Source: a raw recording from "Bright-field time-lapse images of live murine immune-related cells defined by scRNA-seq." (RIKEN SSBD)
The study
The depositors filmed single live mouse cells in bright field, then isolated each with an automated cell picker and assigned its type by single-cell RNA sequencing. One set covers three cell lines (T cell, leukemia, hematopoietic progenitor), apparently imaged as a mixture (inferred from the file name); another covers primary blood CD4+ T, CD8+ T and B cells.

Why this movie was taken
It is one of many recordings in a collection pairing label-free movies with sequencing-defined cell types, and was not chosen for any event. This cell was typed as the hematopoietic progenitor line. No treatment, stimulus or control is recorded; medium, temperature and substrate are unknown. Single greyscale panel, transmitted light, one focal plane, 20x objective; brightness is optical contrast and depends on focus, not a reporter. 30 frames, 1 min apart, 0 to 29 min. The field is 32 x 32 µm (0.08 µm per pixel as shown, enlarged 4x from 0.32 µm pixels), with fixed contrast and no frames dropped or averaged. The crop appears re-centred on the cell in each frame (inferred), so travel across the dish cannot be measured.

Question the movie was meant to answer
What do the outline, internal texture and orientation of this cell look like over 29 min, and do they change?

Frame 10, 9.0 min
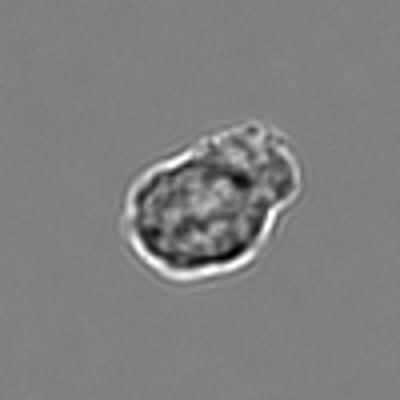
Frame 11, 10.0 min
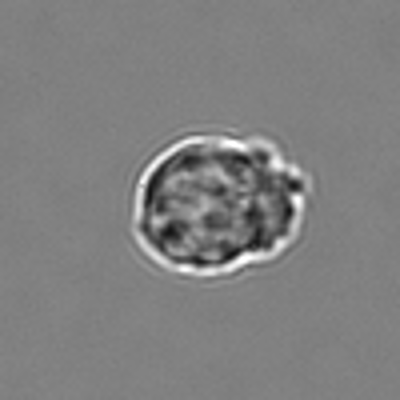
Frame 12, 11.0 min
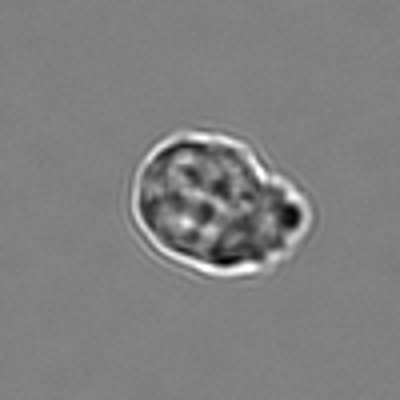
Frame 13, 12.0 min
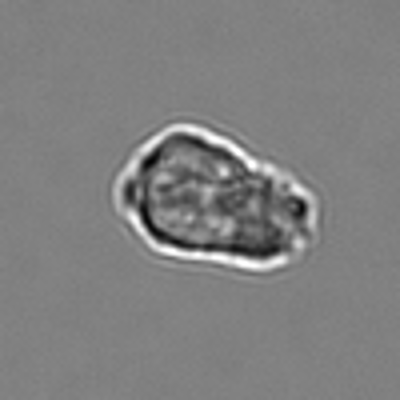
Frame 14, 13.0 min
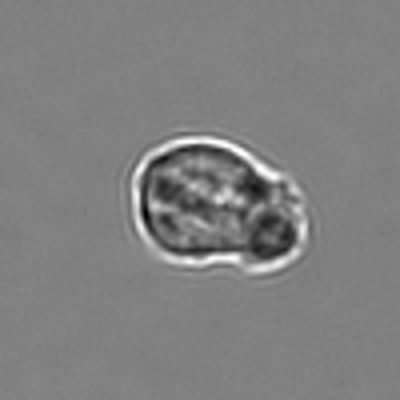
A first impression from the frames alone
Long one-handed in-plane turn that does not look like simple rolling. From 9 to 25 min the protrusive end turns almost always clockwise as displayed, from pointing up and right to pointing up and left the long way round. It hesitates only at 18-21 min, and the notes found the heading barely changed. A body about 12 µm across rolling without slip along the measured path of about 165 µm would make roughly four revolutions about an axis lying in the dish plane, carrying the lobe over and under the body. Instead the lobe projects from the outline in nearly every frame, and length stays within about 13.5-16.5 µm. That points to spin about the viewing axis or a polarity site migrating around the cortex. A chiral actomyosin torque, known in other cell types, is a speculative cause; an off-centre drag or adhesion point is a plainer one. Sampling at 1 min could still hide faster tumbling.

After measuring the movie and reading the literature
Drifting blood progenitor cell slowly swings its lobe round
One mouse blood progenitor cell swung its lobe most of the way round while travelling in a nearly straight line; what moved and turned it was not tested, and two other cells of the same type turned in both directions.

What is missing comes first: nothing here tests what moves or turns this cell. That needs flow measured with inert particles and fast 3D imaging.

The cell is a rounded body with one active lobe. From 9 to 25 min the lobe swings 286° clockwise on screen in 12 of 16 steps, with a 30° reversal at 18-21 min and one 68° step near the end. Before and after there is little net turn. Random step signs give a run this one-sided about 1% of the time, or 2.6% without the large step; the run was picked after looking.

The crop follows the cell, but background patterns reveal the shifts, and a piece of debris confirms them to within a pixel. The cell travels 163 µm almost straight at 6 µm/min. Its lobe starts beside the heading, then leads, then trails, so steering by a polarised cell is a poor account. All 4 of the 6 filmed cells that travel have a downward component in the image, which hints at passive transport, but two tracks are incomplete and four is few. The debris stayed with the background, so it gives no sign of flow.

Does the body turn? In this cell, partly. Texture fits the lobe's step better than its reverse in 14 of 15 large steps, but better than no turn in only 9-10, and masking the lobe reduces that to 7 of 15; in the 9-25 min window p then ranges from 0.02 to 0.12. Lobe replacement therefore remains a serious rival. A sister progenitor, 2_40, shows clear whole-body yaw: interior and outline agree (Spearman 0.94), turning +80°, then -113°, then +25°.

No-slip rolling would need 4.6 turns, yet the lobe is in outline in all 30 frames. Rolling is disfavoured, but one focal plane at one frame per minute could hide rocking or brief tumbling. Cropping cannot create rotation; enlargement and fixed contrast do not affect angles at this scale.

Handedness fails the first reader's own test: 2 of 2 other measurable progenitor cells turn both ways.

The record does not mention turning, and no paper was found. Nearest opened work is rotation of leukocytes travelling near a surface, where the axis and conditions differ; chiral rotation in spread epithelial cells is far slower. What remains is a description of one cell whose lobe direction is uncoupled from its travel, most simply a drifting, yawing, shape-changing cell.

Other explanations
(1) Mostly lobe-site migration or replacement on a body that turns little: about 25%. For: lobe shrinks at 8 min; -68° step lacks a texture match (-16°, weak); masking the lobe weakens the body signal (step beats zero in 7 of 15). Against: masked texture still prefers the lobe direction over its reverse in 10-12 of 15.
(2) Active crawling or swimming plus reorientation: about 18%. For: active shape, plausible speed, debris not carried along. Against: 0.94 straightness while the axis turns 286°.
(3) Rolling or tumbling about an in-plane axis, aliased by 1 min sampling: about 5%. For: steps of up to 11.7 µm/min would give up to about 110° per min; weak texture matches could reflect it. Against: lobe in outline in 30 of 30 frames. No-slip rolling disfavoured; slipping or rocking not excluded.
(4) Intrinsic chiral torque: about 1%. For: p about 0.01 after selection. Against: reversal in 2 of 2 other measurable progenitor cells.
(5) Segmentation, re-centring or projection artefact: about 1% for the turn itself; overlay follows the lobe, and re-centring shifts but does not rotate.

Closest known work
Nearest: PMC5349612 (opened), HL-60 leukocytes under imposed flow, tracked by a spot on the cell; freely floating cells near the surface rotate much less per distance than rolling ones. Same: leukocyte-like cell travelling with less rotation than no-slip rolling. Differs: known shear, selectin surface, fast sampling, rotation about an in-plane axis. Left as new: only a description of irregular in-plane yaw of a lobed progenitor cell uncoupled from its heading.
PMC12387757 (opened): single Caco-2 cells, clockwise nuclear and cytoplasmic rotation about 50°/h, driven by an actomyosin ring. Differs: spread epithelial cells, always one direction, about twenty-fold slower than 286° in 16 min.
PMC12148041 (opened): fly fat body cells swim by random walk through actomyosin waves. Differs: no straight path.
PMC3212573 (opened): Dictyostelium swims about 3 µm/min towards its pseudopods. Differs: here direction does not follow the protrusion.
PMC9614430 (opened): review of amoeboid swimming, background.
Not opened: PMC4269833, chiral torque in the worm embryo cortex; PMC2794375, uropods in primitive hematopoietic cells.

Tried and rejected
Lobe as trailing uropod of a cell steering along a curve: rejected, net heading stays near -36° while the lobe goes from side to front to rear. Farthest-contour-point angle: jumps after 23 min to another part of the outline; lobe centroid and body-to-centroid angles agree. Single-pair texture rotation in this cell: ambiguous (correlation about 0.5 against null mean 0.44), several confident-looking matches near 150° conflict with the lobe. Texture test in 16_63: supports body turning unmasked (p 0.01-0.03) but not with the lobe masked (p 0.09-0.19). Angle series for 7_30, 5_84, 10_53 discarded. Path of 16_63 after it meets another cell and of 5_84 beside its neighbour: incomplete. Two searches, on near-wall rotation and on convection, could not be run, so the literature on those is unchecked.

